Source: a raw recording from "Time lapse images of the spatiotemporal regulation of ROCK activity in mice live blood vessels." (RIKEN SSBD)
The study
Subcutaneous arterioles of living mice were imaged by two-photon microscopy before and after focal laser ablation, a model of vasospasm. Mice carried a FRET biosensor for ROCK, ERK or PKA, or a calcium sensor in smooth muscle; some received drugs or PBS.

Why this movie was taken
It is one of several PKA-sensor ablation recordings; no drug is listed. One optical plane, 145 x 36 µm, 0.284 µm/pixel. Top: grey, total sensor fluorescence (structure, not activity); blue, second harmonic of collagen or striated muscle (inferred). Bottom: FRET/CFP ratio relative to baseline, blue 0.8 through green 1.05 to red 1.3 (higher = more PKA activity), dimmed where signal is weak, grey where a detector saturated. 47 frames, 5.01 s apart, 0-233 s. Frames 1-10 are baseline; 11-22 are black, with no images. Ablation fell in this gap (inferred; moment and number of shots unknown); imaging resumes at frame 23 (112 s). The sensor is not specific to smooth muscle. Ratios are uncalibrated, can drift or shift with focus, and are unreliable in burned tissue and flowing blood. Oblique streaks in the lumen are probably moving blood cells. No motion or focus correction.

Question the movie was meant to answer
Does PKA activity in the arteriole, or the vessel's shape, differ before and after focal laser ablation, and if so where and when?

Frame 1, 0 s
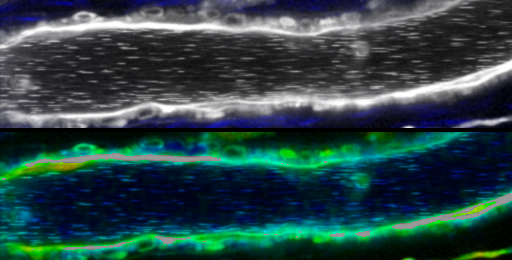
This is a small living arteriole cut lengthwise: a continuous bright inner lining, probably endothelium with closely apposed muscle, encloses a lumen of roughly 20 µm. Outside it sit rounded or ring-shaped cell profiles, probably smooth muscle cells that encircle the vessel and are therefore cut across. Second-harmonic signal marks the surrounding connective tissue, probably collagen.

In arterioles generally, smooth muscle sets diameter by balancing contraction, driven by calcium and ROCK, against relaxation. Signals that raise cAMP, such as prostacyclin or β-adrenergic agonists, activate PKA; in coronary muscle PKA restrains RhoA, which frees myosin phosphatase and favours relaxation (PMC5344336). Laser injury will test whether PKA activity falls as the vessel constricts, rises as a brake, or stays unchanged, and whether any response spreads beyond the damaged site.

For now the vessel is open and perfused: the lumen is 20-23 µm in one half, dips to a shallow natural waist of about 16 µm near the middle, and is filled with streaks that fit fast-moving blood cells. Two rounder bodies in the lumen may be slower or wall-associated leukocytes. PKA ratios along the wall lie mostly close to the baseline reference, as expected before injury. A small area outside the upper wall, between two ring-shaped cells, already reads low, and a few outer cells read slightly higher than their neighbours. The higher patches bordering saturated wall are not safe evidence of stronger PKA activity.

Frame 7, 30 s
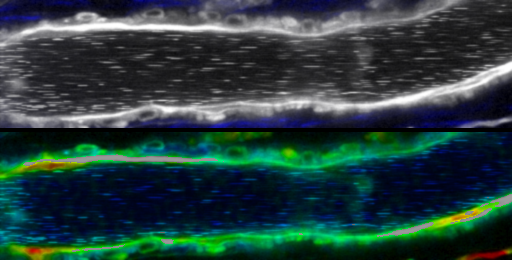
The arteriole stays open over these 30 s of baseline and, if anything, relaxes slightly. Its lining keeps the same course and streaks still fill the lumen, so blood keeps moving; the two linings part by about 0.5-1 µm in most places. Collagen outside moves about as much as that in places, so a small loss of tone and a slow shift of the plane are both possible.

The PKA ratio is less steady. It creeps up along much of the wall, and more strongly at a few places: the lower wall near both ends of the field and a thin structure outside the vessel, which climbs to the top of the scale. Rising cAMP in those cells would fit slight dilation. But total fluorescence falls by about a tenth and saturated stretches shrink over the same period, so bleaching, sensor drift or a slow focus shift is at least as likely. A modest rise after ablation would therefore not by itself show an injury response.

The two lumen bodies keep their places despite the flow, and one fades into a faint band across the lumen. That makes free leukocytes unlikely; adherent cells or wall lying just above or below the plane fit better.

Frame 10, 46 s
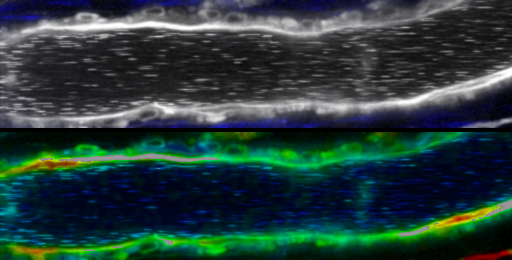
The arteriole reaches the end of its baseline still open and slightly wider than it began. Across the whole baseline its linings have parted by about 1-1.5 µm; the lumen is 23-24 µm in its widest half, about 20 µm at mid-vessel and about 17 µm at its natural waist. The lower wall moved outward more than the collagen beside it, so muscle may be easing a little, though drift toward the vessel's midplane would look the same. The same smooth muscle profiles line its outer side, and blood cells keep streaking through. The wall shows small kinks that shift from one image to the next, as on the lower wall. They do not build into a narrowing, so they are probably heartbeat or breathing displacing the vessel while each image is scanned, rather than muscle contracting.

PKA ratio keeps creeping up: outer cells have gained about 0.04 since imaging began, and the bright lining slightly more, while the hot patch at one end of the lower wall eases and the one at the other end persists. Because fluorescence falls steadily and saturation still shifts along these stretches, bleaching, drift or focus remains as plausible as changing cAMP. An injury response would need to exceed this creep.

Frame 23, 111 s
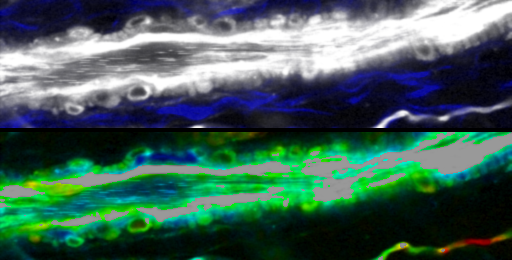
Between the last baseline image and this one the arteriole has constricted strongly along the whole field. The lumen is down from about 21 µm to roughly 8 µm where it stays clear, and in the other half longitudinal bright folds almost fill it. The outer width shrinks too, and collagen and the thin outer structure move inward with the wall, while the same ring-shaped cells remain recognisable, so muscle shortening fits better than a focus shift alone. The lining probably buckles lengthwise as the muscle rings tighten, while the cross-cut muscle cells bulge outward. Streaks in the open part suggest blood still moves there.

Calcium entry and ROCK, triggered by injury, probably drive this, but neither is measured here. PKA shows no matching vessel-wide fall: readable outer cells stay close to their last baseline level, some slightly higher. The low-ratio patch outside the upper wall was already there at baseline and is no larger now, so it does not mark a burn. Companion recordings of the same experiment show the injury as a brilliant, low-ratio scar, later with clot; nothing like it lies in this plane, so the injury probably sits outside it. The brightened, crowded lining is saturated and its PKA activity is unknown.

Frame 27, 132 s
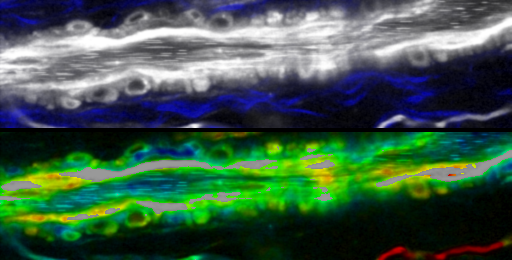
One end of the arteriole is reopening within about 20 s while the rest stays narrow. For the first 10 s the longitudinal folds there only thin out; they then separate, leaving by 132 s a clear lumen roughly 7 µm wide where it meets the folded zone, with blood-cell streaks. The wall's ring-shaped cell, collagen and the thin outer structure shift outward by 1-2 µm there while tissue in the opposite half slides slightly the other way, which supports local muscle relaxation or blood pressure refilling the segment, although drift into the lumen's midplane could add to it. The middle stays crowded with folds, and the opposite half has hardly widened, so recovery is segmental.

PKA ratio rises in patches along the lining at both ends and at mid-vessel, and outer cells creep up with it. cAMP-driven relaxation could explain the reopening end, but the opposite end rises without dilating. The thin outer structure also climbs, much as it did after imaging began at baseline, and fluorescence and saturation fall. Bleaching or focus drift is therefore a strong alternative. The low-ratio patch beside the upper wall shrinks slightly.

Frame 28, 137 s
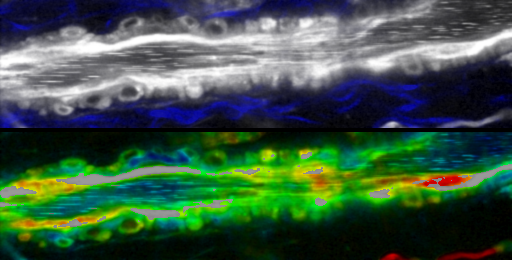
The reopening end of the arteriole widens a little further and carries blood more clearly, while the middle stays crowded with folds and the opposite half keeps nearly the same narrow lumen. The whole tissue slides by roughly 1-2 µm across the vessel and nearly as far along it, but at the reopening end the lower wall moves nearly 3 µm and the facing wall much less. That leaves a net widening of 1-2 µm, and more blood-cell streaks fill the space. Smooth muscle is probably relaxing there, or pressure is refilling it.

A stretch of lower lining at this end now reads at the top of the PKA scale. It was mostly saturated 5 s ago, so it has been unmasked, not shown to rise. High PKA activity would fit local relaxation, but near-saturated ratios are unsafe. Outer muscle cells show no matching change, and the low-ratio patch, present since baseline, remains.

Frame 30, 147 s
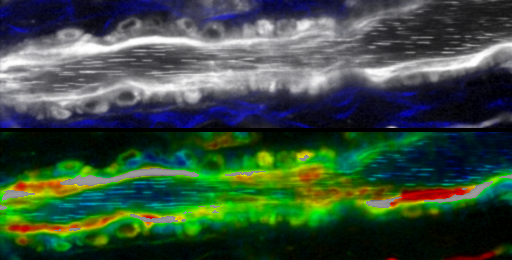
The arteriole keeps reopening, and the opening now spreads from the relaxing end toward the middle. Where that end joins the crowded zone, the lumen widens over 10 s from roughly 8 to 13 µm, and blood-cell streaks enter space that folds occupied. The lower wall moves outward about 3 µm while nearby collagen moves about 2 µm, so sliding tissue explains only part of this. The cross-cut muscle cells there flatten against the wall, as expected when rings lengthen. Falling muscle tension probably lets pressure unfold the lining. In the middle, folds thin and separate but remain. The opposite half has begun to follow, widening by about 1-2 µm, most at its far end.

PKA ratio climbs further along the lining: the hot stretch at the reopening end lengthens, and readings rise at the opposite end and mid-vessel. Rising cAMP could assist relaxation, but saturation keeps shrinking and the climb includes the still-folded middle. Outer muscle cells, including a cluster on the upper wall at mid-vessel that now reads about 1.1, creep up together at roughly the pace seen before injury, so a muscle PKA response is not established.

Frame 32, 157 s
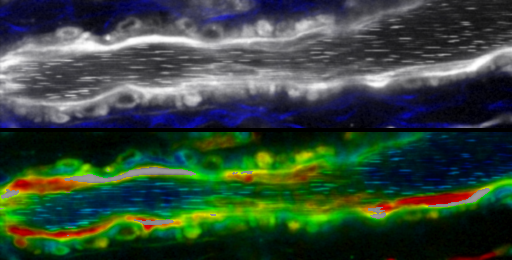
The arteriole now reopens along nearly its whole visible length. In the crowded middle, most folds thin or leave the plane and blood-cell streaks run between the walls, joining the open segments into one lumen, though a lens-shaped fold still projects from the lower lining. The opposite half, which had lagged, widens by about 2 µm to roughly 11-12 µm and loses its haze. Near the reopening end, the lower wall moves outward about 2 µm, adjacent collagen about 1 µm, and the thin outer structure hardly at all, so this is real dilation, not just sliding tissue. Muscle tension is probably falling throughout, with restored pressure smoothing the lining.

PKA ratio climbs along the opposite half's lining, now while it dilates, so cAMP-assisted relaxation is possible. Yet saturation keeps shrinking and total fluorescence keeps falling, while outer muscle cells only creep up as they did before injury, so it stays unproven. The falling mid-lumen ratio mainly reflects folds giving way to blood.

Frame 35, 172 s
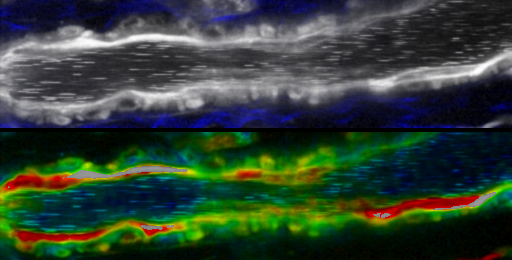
The arteriole keeps relaxing, and the last large fold in its middle gives way. The lens-shaped fold fades within 10 s and merges into the lower lining, leaving a continuous blood-filled channel, though that lining stays hazy and partly folded. In the half beside the low-ratio patch, the lumen widens by 2-3 µm to roughly 14 µm, still well short of baseline. Cross-cut muscle cells flatten on both walls: one bright round profile on the lower wall becomes oval and moves outward about 1 µm, while fibres just outside move much less. Muscle rings are thus probably lengthening as tone falls and pressure stretches them. The movement slows over the last 5 s.

PKA ratio at the mid-vessel upper lining keeps climbing after saturation there clears, so unmasking alone does not explain it; rising cAMP, bleaching or a focus shift could. Outer muscle cells creep up by about 0.02 in these 15 s, no faster than part of the lining did before injury, so dilation still lacks a clear muscle PKA signal. The low-ratio patch is fading as the vessel reopens: it covers about half the area it did 15 s ago.

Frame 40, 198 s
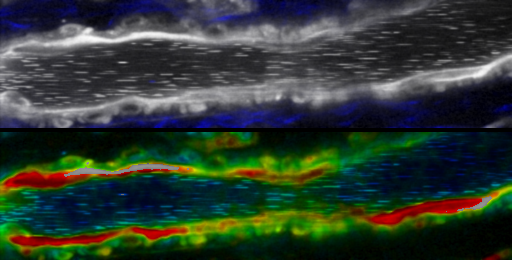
The arteriole keeps relaxing, gradually and segmentally. In the half beside the low-ratio patch, the lumen gains 2-2.5 µm over 25 s, reaching roughly 16-17 µm, as the kinked lower lining straightens. A round muscle profile there moves out about 1 µm while the collagen beyond it hardly shifts. At this half's far end, where the walls had curved together, they now part and blood streaks run through; over the last 10 s or so a ring-shaped cell comes into view there, bulging from the lower lining. Falling muscle tone and pressure probably stretch the rings together. The middle clears more haze from its lower lining but stays hazy and narrowest, at about 10 µm; the first end to reopen gains only about 1 µm.

PKA ratio along the lower lining in the widening half merges from separate hot patches into one continuous stretch. Part was unmasked as saturation cleared, but the readable gap between patches also rises. That fits cAMP-assisted relaxation, yet the smoothing lining also changes what lies in the plane. Outer muscle cells rise slightly together, by about 0.02, a pace no faster than their drift before injury. The low-ratio patch has almost gone.

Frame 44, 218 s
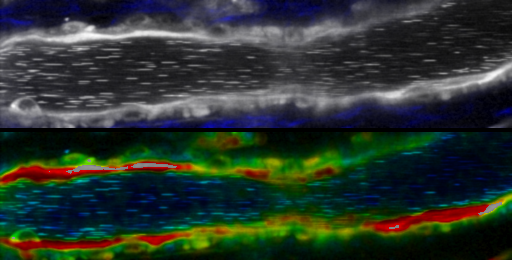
The arteriole keeps relaxing, and the half beside the former low-ratio patch nears its baseline size. Its lumen gains 2-2.5 µm, to roughly 19 µm against 21-24 µm before injury, as the lower lining moves outward and straightens. Collagen moves too, so part of this is tissue sliding. The first end to reopen is still dilating: its round muscle profile moves outward about 2 µm, against about 1 µm for nearby collagen, mostly in the last 5 s, while the neighbouring dark profile flattens. That fits muscle rings stretched by pressure as tone falls. The middle gains 1-2 µm but remains a waist of about 11 µm at its narrowest. A shallower waist of about 17 µm lay there before injury, so only part of it is residual constriction.

The ring-shaped cell at the far end of the lower wall now bulges clearly into the lumen and has moved further along than the wall beside it. It could be an adherent leukocyte or a wall cell brought into plane.

PKA readings stay high along the lining without an abrupt rise. Mid-vessel hot patches shift and split, and saturation reappears at the reopening end, so bleaching alone cannot explain the changes; focus and lining compaction probably contribute. Outer muscle cells now read about 1.1, reached gradually.

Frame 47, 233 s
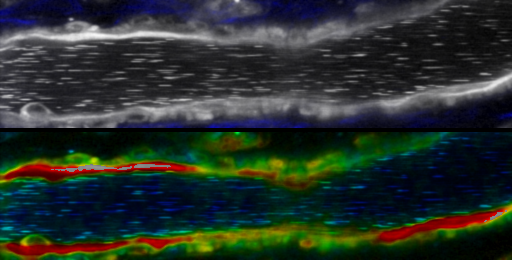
The arteriole keeps relaxing, including at its waist, where haze over the lower lining clears and the lumen gains 1-3 µm, to about 12-14 µm against roughly 17 µm before injury. The last folds are probably being smoothed out as muscle tone falls. The half beside the former low-ratio patch gains another 1-2 µm, to about 20-21 µm against 21-24 µm. At the first-reopened end the lower wall moves outward about 2 µm and collagen about 1 µm, so roughly half of the shift there is sliding; that end is back to its baseline width. Recovery is nearly complete but uneven after two minutes of imaging.

The ring-shaped cell bulging into the lumen advances about 2.5-3 µm along the wall in 15 s, but the wall and collagen beside it slide 1-1.5 µm the same way. Its own progress is thus only about 1-2 µm. That fits a crawling leukocyte, though unrolling of the wall at this end could contribute.

PKA stays high along the lining, and the waist's lower lining eases as its haze clears; outer muscle cells stay about 0.1 above reference, without a step. Ablation was thus followed by strong, reversible constriction. The PKA rise is gradual, began before injury and accompanies falling fluorescence and clearing saturation, so neither constriction nor recovery can be tied to it.

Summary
Smooth muscle rings set arteriole diameter by balancing calcium- and ROCK-driven contraction against relaxation, which PKA can favour. During baseline (0-46 s) the vessel stayed open and perfused, with a lumen of about 20-24 µm in one half and a natural waist of 16-17 µm near the middle; it widened by about 1 µm. By 111 s, after the unseen ablation, it had constricted along the whole visible length, to about 8 µm where the lumen was clear. Elsewhere the lining buckled into folds that almost filled it, and muscle cells bulged outward.

Reopening was segmental. One end opened between about 121 and 132 s, the opening spread toward the middle by 147 s, and the other half began to widen by then and clearly did so by 157 s. The last large fold gave way by 172 s. At 233 s the first end was back to baseline width, the other half was at 20-21 µm, and the waist was at about 12-14 µm. Falling muscle tone and restored pressure probably smoothed the wall together.

PKA ratio along the lining, already rising at baseline, climbed to the top of the scale in long stretches during reopening. Outer muscle cells rose more gently, to about 1.1.

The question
Partly. Shape clearly differs: open at 0-46 s, strongly constricted at 111 s, widening at 147 and 172 s, mostly recovered at 233 s. Onset is lost in the gap. Three companion recordings also constrict across the ablation gap, which supports the link to injury.

For PKA, 111 s shows no fall and almost no step: outer cells read about 0.97 just before the gap and 0.98 just after, though most of the lining is saturated. Both then climb. Outer cells rise about 0.06 per minute after injury, against about 0.04 per minute at baseline; the bright lining rises about 0.14 per minute, against 0.06 overall and about 0.15 in its fastest baseline stretch. Fluorescence fell 12% during baseline and by nearly half during recovery, and a thin structure outside the vessel climbed to the top of the scale before any injury. Bleaching, detector limits, focus and changing lining geometry can therefore explain most of the rise; some PKA activation during recovery is possible but not shown.

No burn scar or clot lies in this plane, unlike in the companions, so the response cannot be mapped by distance from the injury. The low-ratio patch outside the upper wall predates ablation and fades during recovery, so it does not mark damage.

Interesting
1. Constriction folded the lining lengthwise, and the middle recovered last. It was already the narrowest part, so a thicker or more toned muscle coat, or proximity to an out-of-plane injury, could explain the lag. Folding is well supported; the cause is not. Volumetric imaging with a recorded ablation site, alongside calcium and ROCK sensors, would test this.

2. The lining's ratio rose more than that of the outer cells. Endothelium may raise cAMP as flow returns, but the lining was also brightest, most often saturated and already drifting fastest, so detector limits may exaggerate the difference. Confidence is low. A phosphorylation-dead control sensor, uninjured recordings of the same length, lower gain and PKA or prostacyclin-synthesis inhibition would separate these.

3. A ring-shaped cell came into view at one end from about 187 s, bulged into the lumen and advanced about 5.5 µm between 203 and 233 s, of which 1.5-2.5 µm was sliding of the wall. The remaining 3-4 µm fits a leukocyte crawling on the endothelium; in inflamed mouse intestine neutrophils crawl for a few minutes before leaving the vessel (PMC7383902). Confidence is low to moderate, because unrolling wall or a focus shift could bring in a wall cell. Labelled leukocytes, adhesion-blocking antibodies and unablated vessels would test it.

